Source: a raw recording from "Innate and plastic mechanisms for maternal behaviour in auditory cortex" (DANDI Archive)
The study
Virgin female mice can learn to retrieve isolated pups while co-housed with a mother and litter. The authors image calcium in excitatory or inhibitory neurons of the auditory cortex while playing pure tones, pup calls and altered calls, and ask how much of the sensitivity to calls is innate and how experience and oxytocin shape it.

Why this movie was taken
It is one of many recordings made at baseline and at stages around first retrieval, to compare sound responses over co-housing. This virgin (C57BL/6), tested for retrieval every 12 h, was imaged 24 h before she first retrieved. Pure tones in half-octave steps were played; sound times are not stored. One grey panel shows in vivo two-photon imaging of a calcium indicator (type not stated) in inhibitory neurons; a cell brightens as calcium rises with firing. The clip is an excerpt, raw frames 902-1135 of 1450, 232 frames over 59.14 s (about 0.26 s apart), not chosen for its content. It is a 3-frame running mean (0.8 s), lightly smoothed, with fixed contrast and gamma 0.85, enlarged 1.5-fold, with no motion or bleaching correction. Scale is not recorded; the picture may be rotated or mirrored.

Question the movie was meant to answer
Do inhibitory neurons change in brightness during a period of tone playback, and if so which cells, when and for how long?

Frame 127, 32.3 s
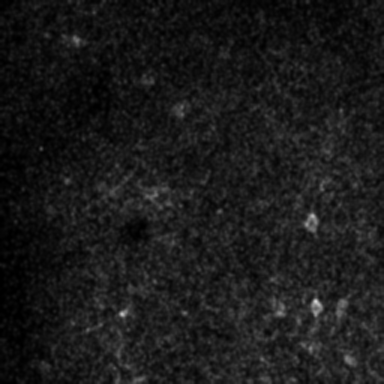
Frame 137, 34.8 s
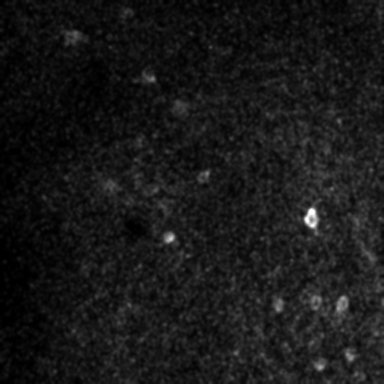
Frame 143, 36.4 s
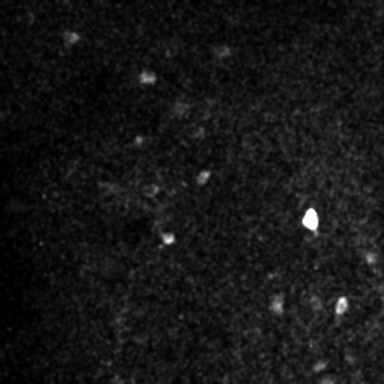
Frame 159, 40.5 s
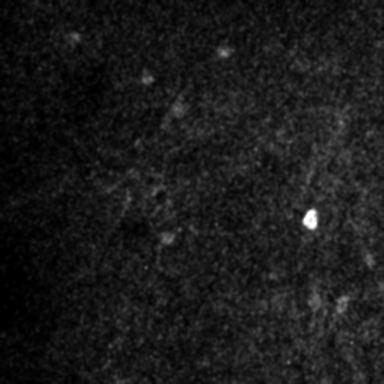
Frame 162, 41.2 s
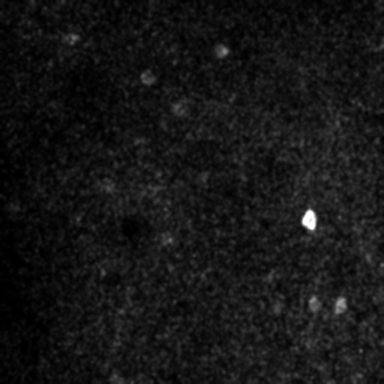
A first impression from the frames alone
Broad interneuron recruitment just after the tissue springs back from a 3 s displacement. Seen: between 34.6 and 37 s about ten somata brighten over a second or more, at different times, just after the tissue returns from a sideways and depth displacement. The left neighbour and the broad distant soma do not join. Inference: an arousal- or movement-linked input, a rebound as movement ends, or a sound that also startled the animal could recruit the group. Starting after the displacement rather than during it would be unexpected for a purely movement-locked signal, but somata were poorly focused during the displacement, so the true onset may be hidden. Established: running is linked to higher interneuron activity in sensory cortex.

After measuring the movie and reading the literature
Interneurons brighten together after the brain shifts back
Ten of 17 measured spots in a mouse's auditory cortex brightened together, mostly within half a second of the imaged tissue settling back from a four-second shift, but that moment also falls near an inferred tone time, so this one event cannot show whether sound or movement caused it.

The observation holds. The tissue shifts sideways and in depth from 30.0 s to about 34.5 s and returns; a soma-masked comparison shows the usual plane nearly back by 34.5 s. At about raw frame 1039 (34.8 s) 10 of 17 marked somata begin to brighten, most within about 0.5 s of one another; seven exceed nine times their own scatter. Peaks are then staggered: vessel, mid-field and bottom cells fade within a second or two, while the bright and edge cells last longer. The broad soma does not join and the lower-middle cell dims. Two corrections: the displacement lasts about 4.3 s, and it is the peaks more than the onsets that differ.

Could the picture-making have produced it? The 3-frame mean blurs onset by one frame and saturation clips three cells, but neither creates a rise in selected cells under fixed contrast. Motion is uncorrected and matters: shift and plane match explain 70% of the ensemble's variance outside the event, yet the event stands 12.3 SD above that model. The excerpt limits us to one return.

The cause is not shown. No tone log, running record, pupil record or inert marker exists here. Tone times can be inferred: both pure-tone movies of another mouse show soma onsets on a 20-frame (5.12 s) grid with no responding cells off-phase. That phase also gives the largest background rises in this movie outside the event (rank 1 of 20). The event starts at the early edge of a slot and recruits 8 of 30 regions, like strong tones in the other mouse. A tone response is therefore my best guess, at 45%. Against it, the rise is about one frame early, other soma onsets in this clip are not grid-locked (p 0.40), and a chance match is 15-20%.

Movement or arousal is close behind, at 40%. Image speed leads the ensemble's rise before and after the event (p 0.0005 each), and 4 of 5 other bouts are followed by a rise. But the lead disappears once shift and plane match are removed, non-joining cells follow speed too after the event, and 0 of 5 other movies shows it clearly. The displacement itself also starts on a slot, so a tone-triggered movement is conceivable.

Tone responses of interneurons, state modulation of auditory-cortex interneurons and tone-triggered movements are all in print. PMC13326863 is the nearest I opened; it studied excitatory cells. What remains is one event in inhibitory cells. The source paper could not be opened. All 1450 frames with tone logs would decide.

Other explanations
1) Movement- or arousal-linked recruitment, including an end-of-movement signal (about 40%). For: the rise begins 0.25-0.75 s after the return movement; image speed leads the rise of the ensemble mean before the event (r 0.36, lag 1 frame) and after it (r 0.47, lag 5), p 0.0005 each; 4 of 5 other movement bouts in the clip are followed by a rise above the clip's 75th percentile (a small sample, threshold just passed in some). A similar set of cells is bright at 0-1.3 s (pattern r 0.84) and 47-50 s (0.64). Against: the lead vanishes after image shift and plane match are regressed out (p 0.055 with the wrong lag before, p 0.51 after), although this may over-correct, as bright cells themselves raise the match; before the event only 1 of 10 ensemble cells passes p<0.01; after the event non-joiners follow speed too (p 0.04); 0 of 5 other movies show it clearly.
2) A tone at the preceding slot startled the animal, and the movement or arousal recruited the cells (about 8%, one case). For: motion starts at raw 1020, mod 20 = 0. Against: speed is not clearly phase-locked elsewhere in the clip.
3) Depth or focus artefact (about 5%). For: shift and plane match explain 70% of ensemble variance outside the event; traces covary with dy up to r -0.67. Against: the event stands 12.3 SD above that model, the plane is back, and cells in one plane decay at different rates.
4) Rebound as inhibition ends (about 2%): untested.

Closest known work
Nearest opened: PMC13326863 (passages): awake two-photon imaging of mouse auditory cortex; tones trigger whisking, whisking co-occurs with body twitches, and some neurons follow movement. Same: tone and movement effects entangled. Differs: excitatory neurons, whisker video, many trials. Left as new: only a single event in inhibitory neurons, cause unknown.
PMC10216262 (passages): SOM and non-SOM neurons of auditory cortex modulated by running and pupil dilation; differs: measured behaviour, population statistics.
PMC6751373 (passages): movement reduces stimulus-related spiking; states that VIP cells are activated by movement and cites elevated firing of putative inhibitory units; differs: electrophysiology.
PMC4460767 (passages): tone-evoked responses of VIP and PV neurons in A1; differs: anaesthetised.
PMC5030095 (abstract only): locomotion raises VIP, SOM and PV activity in visual cortex during visual stimulation.
PMC10499203 (abstract only): auditory cortex encodes sound and locomotion.
PMC7677212: not available.

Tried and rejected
My first draft put movement coupling first; the controls in a check came out against it (lead lost after regressing out shift and plane match; non-joiners positive after the event; 0 of 5 other movies clear), so it was lowered. Soma-onset locking to the tone grid in this movie: not found (p 0.40), though similar onset folding finds it in both NV25 pure-tone movies. A free period scan here did not find 20 frames. Plane match (1-cc) as a motion proxy: p 0.067 over the clip, p 0.34 before the event, positive only after it. phase_cross_correlation failed on a keyword; the z>4 onset script crashed after the NV25 results, rerun at z>2.5. One search for post-movement interneuron rebound found no match.

